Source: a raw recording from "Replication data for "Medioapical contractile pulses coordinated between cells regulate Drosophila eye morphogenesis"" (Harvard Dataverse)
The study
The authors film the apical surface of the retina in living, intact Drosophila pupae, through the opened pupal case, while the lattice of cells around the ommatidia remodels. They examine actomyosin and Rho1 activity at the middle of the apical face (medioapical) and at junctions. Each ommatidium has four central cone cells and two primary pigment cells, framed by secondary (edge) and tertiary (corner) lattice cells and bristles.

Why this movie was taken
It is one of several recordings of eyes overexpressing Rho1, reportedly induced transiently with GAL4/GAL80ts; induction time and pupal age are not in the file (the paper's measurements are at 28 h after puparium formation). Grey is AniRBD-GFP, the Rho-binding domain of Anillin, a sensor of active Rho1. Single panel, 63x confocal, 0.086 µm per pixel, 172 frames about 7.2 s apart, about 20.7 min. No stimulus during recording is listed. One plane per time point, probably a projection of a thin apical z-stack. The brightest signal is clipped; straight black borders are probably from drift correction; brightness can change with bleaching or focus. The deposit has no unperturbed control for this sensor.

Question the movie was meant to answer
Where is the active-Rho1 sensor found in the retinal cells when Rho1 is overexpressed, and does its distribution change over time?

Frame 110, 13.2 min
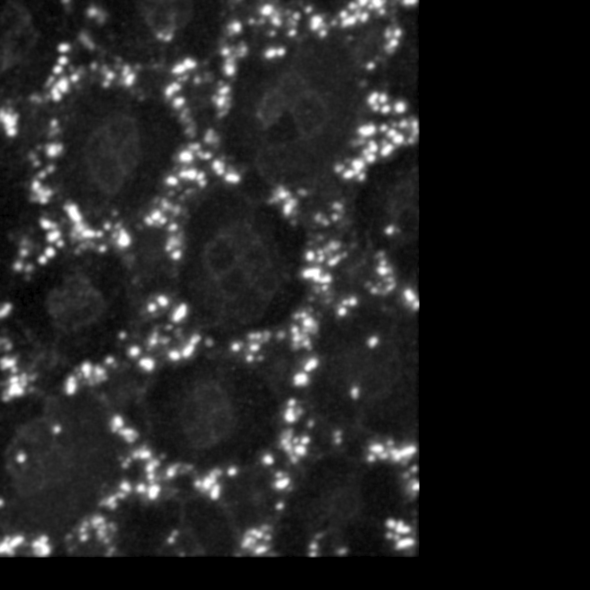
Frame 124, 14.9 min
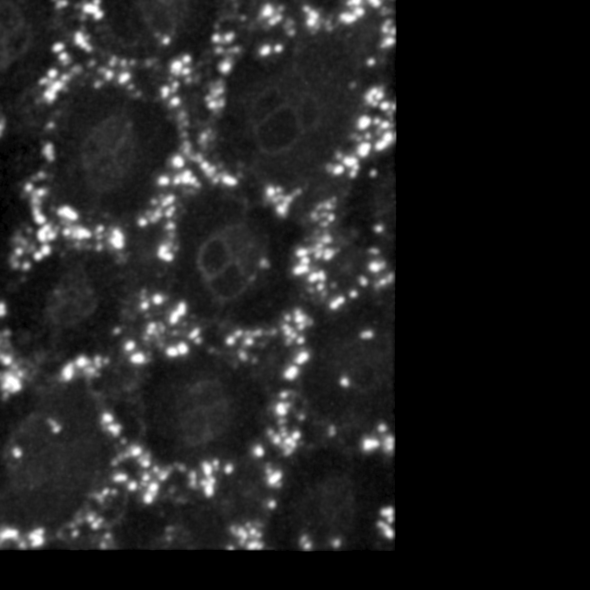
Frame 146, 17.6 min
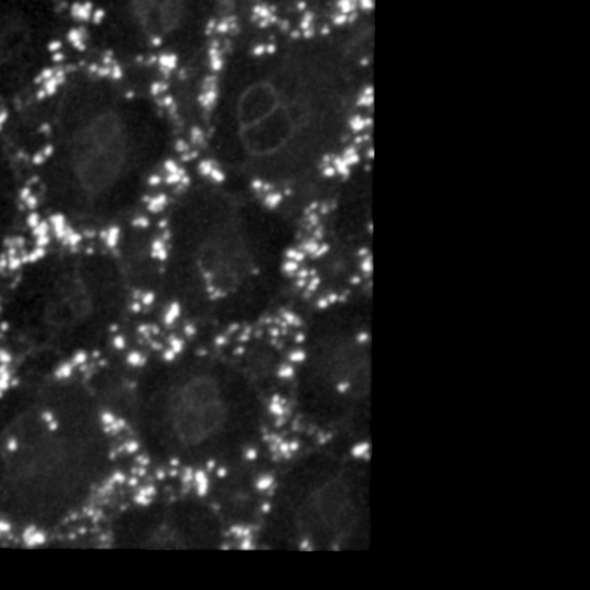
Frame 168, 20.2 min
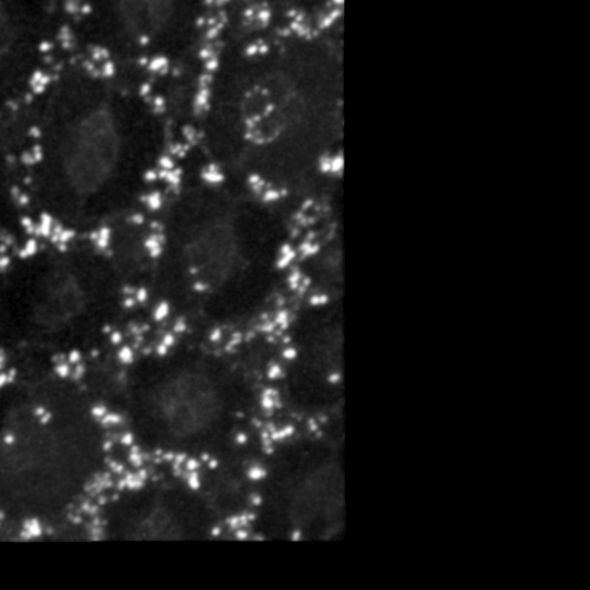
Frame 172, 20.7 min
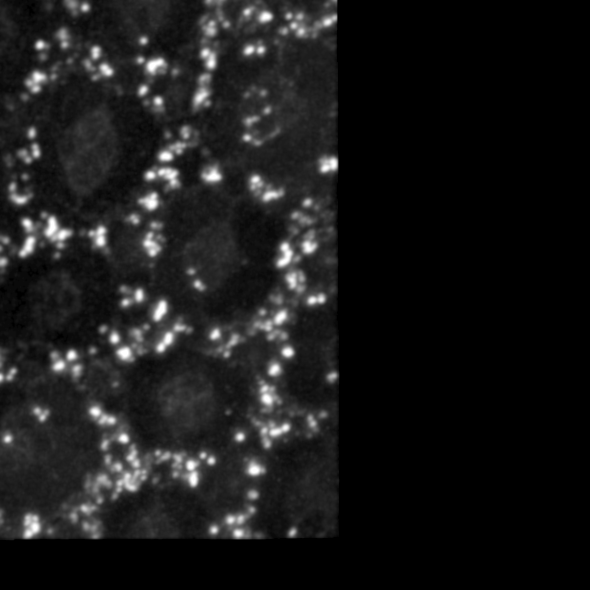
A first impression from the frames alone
Cone cells shift active-Rho1 sensor from a thin smooth ring to a tight beaded ring to isolated puncta as the apex shrinks. Seen: wide, dark-centred cone apices with a thin continuous outline shrink while sensor rises at edge and centre. The ring then beads, leaving puncta on a smaller outline. It recurs in single cells of several ommatidia, out of step with one another, while nearby lattice stays sharp. Established: Rho1-GTP recruits myosin II through Rho-kinase and can contract cortex. Inference: under excess Rho1 a cone-cell contraction may end with the cortex or membrane breaking into clusters instead of a smooth return to baseline. That would be an unusual end state for a Rho pulse.

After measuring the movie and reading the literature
Shrinking cone cells bead their active-Rho outline
In fly eyes with extra Rho1, all eight cone-cell events picked for tracking shrank while a glowing marker of active Rho built up at the cell edge and became spotty; at the one site followed long enough, the spots cleared and returned within about 20 minutes.

What could not be tested comes first. No myosin, membrane, z-stack or normal-Rho1 movie exists for this sensor, so neither the cause of the shrinkage nor the nature of the beads is settled, and a link to excess Rho1 is untested.

What is seen is clear. Cone cells with a wide, dark apex and a thin smooth outline narrow; edge and centre brighten; the outline becomes spotty; puncta remain. I tracked eight visible events, six in four ommatidia of the main movie and one in each other eye. They were chosen, not sampled, so they give no frequency, and the upper-left ommatidium showed no beaded ring in the frames examined. In 8 of 8, area fell 1.6- to 3.5-fold, ring brightness ran opposite to area, sensor above background rose 1.7- to 5.4-fold, and puncta increased. More sensor is therefore recruited, or more of the cell enters the imaged layer.

Is the beading more than uneven brightening? In three of eight (B, C, E) the dim part of the ring lost over 20% while the bright part gained over 20% at near-constant total; no pre-peak window did so. A, D, F and G failed this test and H was marginal. Contrast along the ring rose in seven, barely in G, and fell in F, which already carried a large punctum. So 'the ring breaks into clusters' holds for a minority.

The beads are not a final state at the one site I could follow: 11 puncta at the start, none at 14.5 min, 11 again at 18.8 min. A few lasted 8-10 min, as aggregates would.

Could imaging produce it? Deposited frames are one plane, probably a projection, so a domed apex moving in depth could alter outline size and brightness. Ring brightness followed lattice sharpness in five of eight and opposed it in three. Adjacent cells run out of step, which argues against whole-field focus drift but not local movement. Clipping and repeated frames were excluded. The supplied smoothing is too mild and constant to create a timed sequence (inference).

A contraction pulse fits best (about 75%). For the beads, reversible clustering of overexpressed Rho1 and sensor is my leading choice (about 40%), since the record says aggregates are reported; cortical condensation is next.

The nearest opened work is the worm zygote, where RhoA and myosin foci carry a contractile instability. What is left as new is the cone-cell setting, the smooth-to-beaded outline, and one observed reset. The source paper could not be opened, so it may already describe this. A new case of a known kind.

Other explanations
1. Reversible clustering or aggregation of overexpressed Rho1 with its sensor (about 40% for the beads). For: aggregates are reported for this sensor (record); some puncta last 8-10 min; permanent puncta in other eyes. Against: most new puncta fade and the followed site returned to zero.

2. Contractile condensation of the cortex (about 25%). For: gaps darken as beads brighten at constant total in B, C, E, and in no pre-peak window. Against: not met in A, D, F, G; marginal in H; no myosin.

3. Membrane folds, blebs or endocytosis in a shrinking apex (about 20%). For: surplus membrane is expected. Against: nothing direct; no membrane marker.

4. Domed apices crossing the imaged layer, or projection of a changing z-range (about 15% as the main cause). For: one plane per time point; ring brightness co-varied positively with lattice sharpness in 5 of 8. Against: negative in 3 of 8, adjacent cells out of step, gaps darken beside brightening beads in 3 of 8.

5. Pure compaction of a fixed sensor amount (about 5%). Against: excess rises in 8 of 8, assuming the same depth is imaged.

6. Bleaching, clipping or repeated frames (<2%): tested, not supported.

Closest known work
Nearest opened: PMC5354522 (C. elegans zygote; passages read). Same: active RhoA in pulsatile foci, with a contractile instability that tends to collapse cortex into few regions. Differs: zygote cortex, not an epithelial cell outline. Left as new: the cone-cell setting, the smooth-to-beaded outline during apical shrinkage, and the reset at one site.

PMC10659369 (Drosophila RhoGEF/RhoGAP; passages read): same sensor type; RhoGEF2 overexpression enlarges apical myosin spots. Differs: embryo, no ring beading.

PMC12341579 (wound rings; passages read): myosin clusters in contracting multicellular rings; RhoA correlates with cluster assembly, not cluster behaviour.

PMC4445457 (ventral furrow; passages read): reversible and ratcheted apical pulses; no beading of a Rho ring in the passages read.

PMC5443664 (cone-cell tension; passages read): cone-cell shape depends on contractility; no significant variation in active Rho1 among ommatidial contacts (data not shown).

PMC11378911 (excitable Rho, endothelial cells; one passage read): Rho activity precedes myosin.

PMC10737437 (source): tried, not openable.

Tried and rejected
'Unusual end state': rejected at the one site followed. General gap-to-bead transfer at constant total: first claimed from B and C, then tested in all eight events and found in 3; claim narrowed. Pure compaction: not favoured, excess rose in 8 of 8. Bleaching, clipping, duplicates: not supported. Onset order of area, ring and centre: lags inconsistent in sign, no causal order claimed. J and K as non-beading controls: weak, faint contours. Checks failed on script errors and gave no data.

